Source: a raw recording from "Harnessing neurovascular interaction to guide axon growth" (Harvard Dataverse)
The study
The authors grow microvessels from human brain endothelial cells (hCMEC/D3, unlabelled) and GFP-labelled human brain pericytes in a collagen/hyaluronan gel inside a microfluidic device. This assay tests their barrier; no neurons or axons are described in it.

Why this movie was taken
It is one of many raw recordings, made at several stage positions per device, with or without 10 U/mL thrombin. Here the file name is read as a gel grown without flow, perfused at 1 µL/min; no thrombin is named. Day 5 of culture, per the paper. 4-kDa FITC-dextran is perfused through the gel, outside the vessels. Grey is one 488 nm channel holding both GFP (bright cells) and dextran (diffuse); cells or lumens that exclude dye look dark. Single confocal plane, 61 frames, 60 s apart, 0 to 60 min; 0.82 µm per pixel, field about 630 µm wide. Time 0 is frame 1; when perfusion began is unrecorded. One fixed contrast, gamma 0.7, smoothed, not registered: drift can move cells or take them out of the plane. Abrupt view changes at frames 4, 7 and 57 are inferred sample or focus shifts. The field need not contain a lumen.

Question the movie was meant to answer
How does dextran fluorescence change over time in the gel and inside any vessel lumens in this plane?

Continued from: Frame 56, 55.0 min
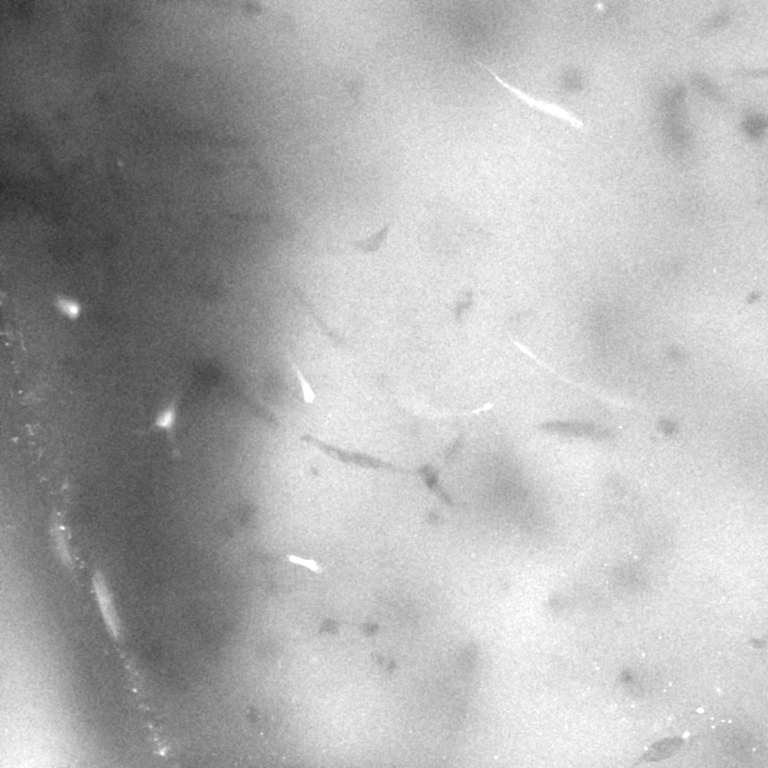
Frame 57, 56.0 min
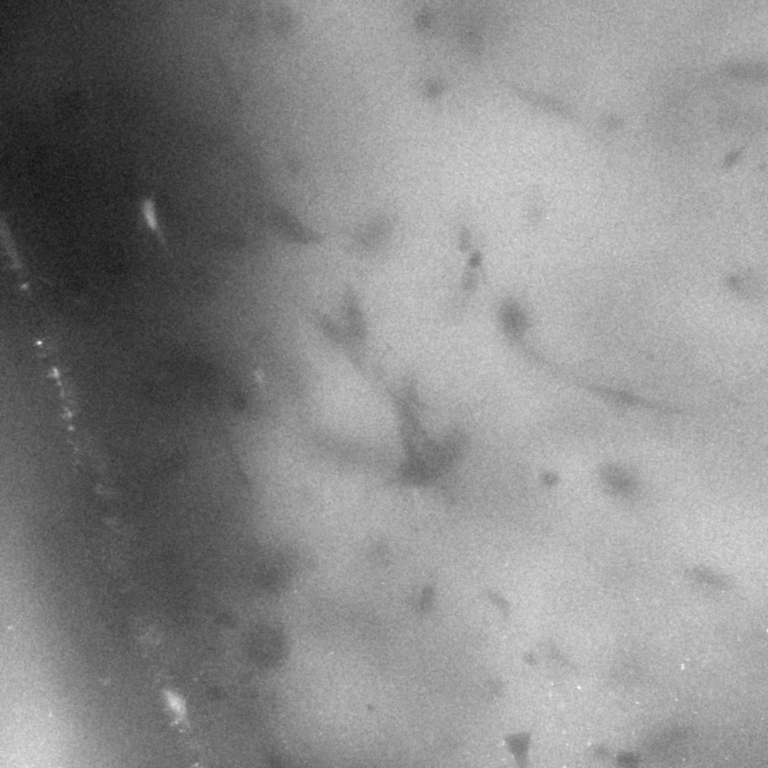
The sample has jumped to a different plane within one minute, so the cells were replaced in view, not rearranged. Most bright pericytes vanish together, and the familiar dark strand gives way to a different strand and a thick, branched profile. Whole cells cannot withdraw and new cords cannot form that fast. Two other positions in the same device change their cells in the same minute, so focus or stage height moved for the whole device. The new dark profiles are probably endothelial cells or cords excluding dextran, but no lumen is resolved.

Dextran signal drops by about a quarter in the open gel, and by the same fraction at those other positions, which fits a change of depth and not washout.

The dye-poor band persists in nearly the same place but loses more, up to half or more of its signal, so its deficit depends on depth. That makes an optical or geometric contribution likelier, though it does not exclude real exclusion. A beaded row still follows the same side, displaced roughly 20–30 µm, which would fit a sloping gel edge that traps particles, although lateral movement could also shift it. Rounded dark bodies along the opposite margin may be unlabelled cells, but they form no continuous lining. Intensities before and after this jump cannot be read as one dextran time course.

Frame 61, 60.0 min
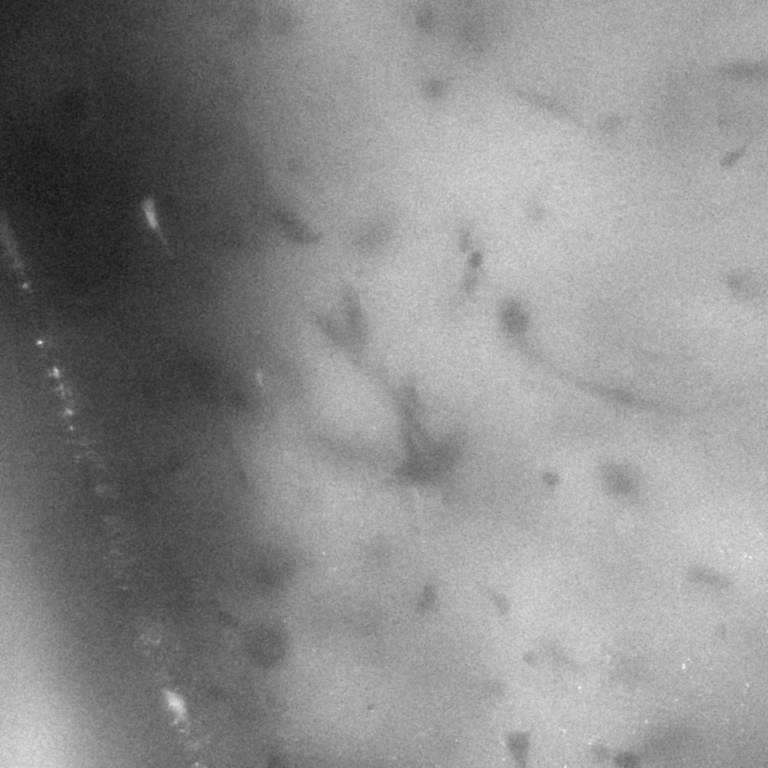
The gel has come to rest in its new plane, with dextran near a plateau. Over four minutes neither the open gel nor the dye-poor band changes beyond frame-to-frame flicker, and cells stay within about 1 µm, so the jump was a single step without measurable creep afterwards. The pericyte in the band shows a slightly longer, crisper tail and the dark, probably endothelial strand a fainter outer end, which fits slight focal drift better than remodelling.

The compact beads in the row keep their positions, as does a small pair out in the gel, while other specks appear for a single frame. Some particles are therefore probably trapped in or on the gel and others mobile.

Over the hour, the gel loaded toward a plateau while the band beside it kept a nearly constant fraction of the gel's signal, until the change of plane lowered that fraction. That constancy argues against slow entry into the band. With no lumen resolved, the movie does not measure endothelial tightness; a depth effect, stable partial exclusion and a dye-free sink all remain possible.

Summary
Brain endothelial cells and GFP pericytes share a gel in which 4-kDa dextran is supplied outside the vessels. An intact endothelial wall should therefore keep a lumen dark as the gel brightens. At 0 min the gel already held some dye, most of it on the side of the spindle pericytes. It loaded fastest from 2 to 6 min, as the gradient across the field evened out, then more slowly, and was near plateau by 44–55 min. A band roughly 150 µm wide stayed dimmer but brightened in proportion, keeping about 30% of the gel's signal. Thin dark profiles, probably endothelial cells or cords, kept excluding dextran, which suggests they stayed largely intact.

The gel also deformed and recovered. Pericytes in the band were pushed about 35 µm together at 2–3 min, recoiled about 20 µm at 5–6 min and crept back to within about 4 µm by 20 min, then slightly past their starting point; far cells moved less. This is viscoelastic strain, probably from a perfusion pulse, not migration. Between 55 and 56 min the plane changed, here and at two other positions in the device, so intensities before and after cannot be joined. Signal was steady from 56 to 60 min.

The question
The movie answers this partly. Dextran rises in the gel throughout loading, as 0, 5 and 28 min show, then levels off by 52 min. The dye-poor band rises in step with no resolvable lag, so late arrival and slow leakage are unlikely; a depth effect, stable partial exclusion and a fast-exchanging dye-free sink remain possible. Its deficit deepened when the plane changed, which favours some depth effect. The lumen half is not answered: no frame shows a lumen enclosed by a wall, so neither filling nor exclusion, and hence no permeability, can be measured. The 60 min frame belongs to another plane and cannot extend the curve.

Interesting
First, one pericyte's bright process appears to shorten in two phases: nearly constant at 70–80 µm until about 20 min, then 60 at 28, 45 at 36 and 40 at 52, while its faintest tip, first reaching about 105 µm, was lost earlier. Another strand came into view beside it, and pericytes elsewhere in the device shortened in view over similar minutes. Focal drift through a tilted cell is therefore likelier than retraction, perhaps helped by brighter gel hiding faint tips. Confidence is moderate; z-stacks with a membrane label, with and without flow, would decide.

Second, a beaded row runs along the spindle pericytes and recurs in the new plane. Its beads mostly stay from minute to minute, whereas specks in the bright region beyond it are never found in place again, and a large clump passes at 13 min. The row is probably the gel's edge against flowing, dextran-rich fluid, with pericytes lying along it. Confidence is fairly good for an edge, low for what lines it. Endothelial junction staining, reflectance imaging of collagen and a depth series would test it.

Third, bright specks become more numerous in part of the gel far from the band from about 8 min onward, and also at another position in the device. They could be dextran aggregates carried in with the perfusate, cell-derived debris or vesicles, or particles entering focus. Confidence is low; a differently coloured dextran, filtered dye and a cell-free gel would separate these.

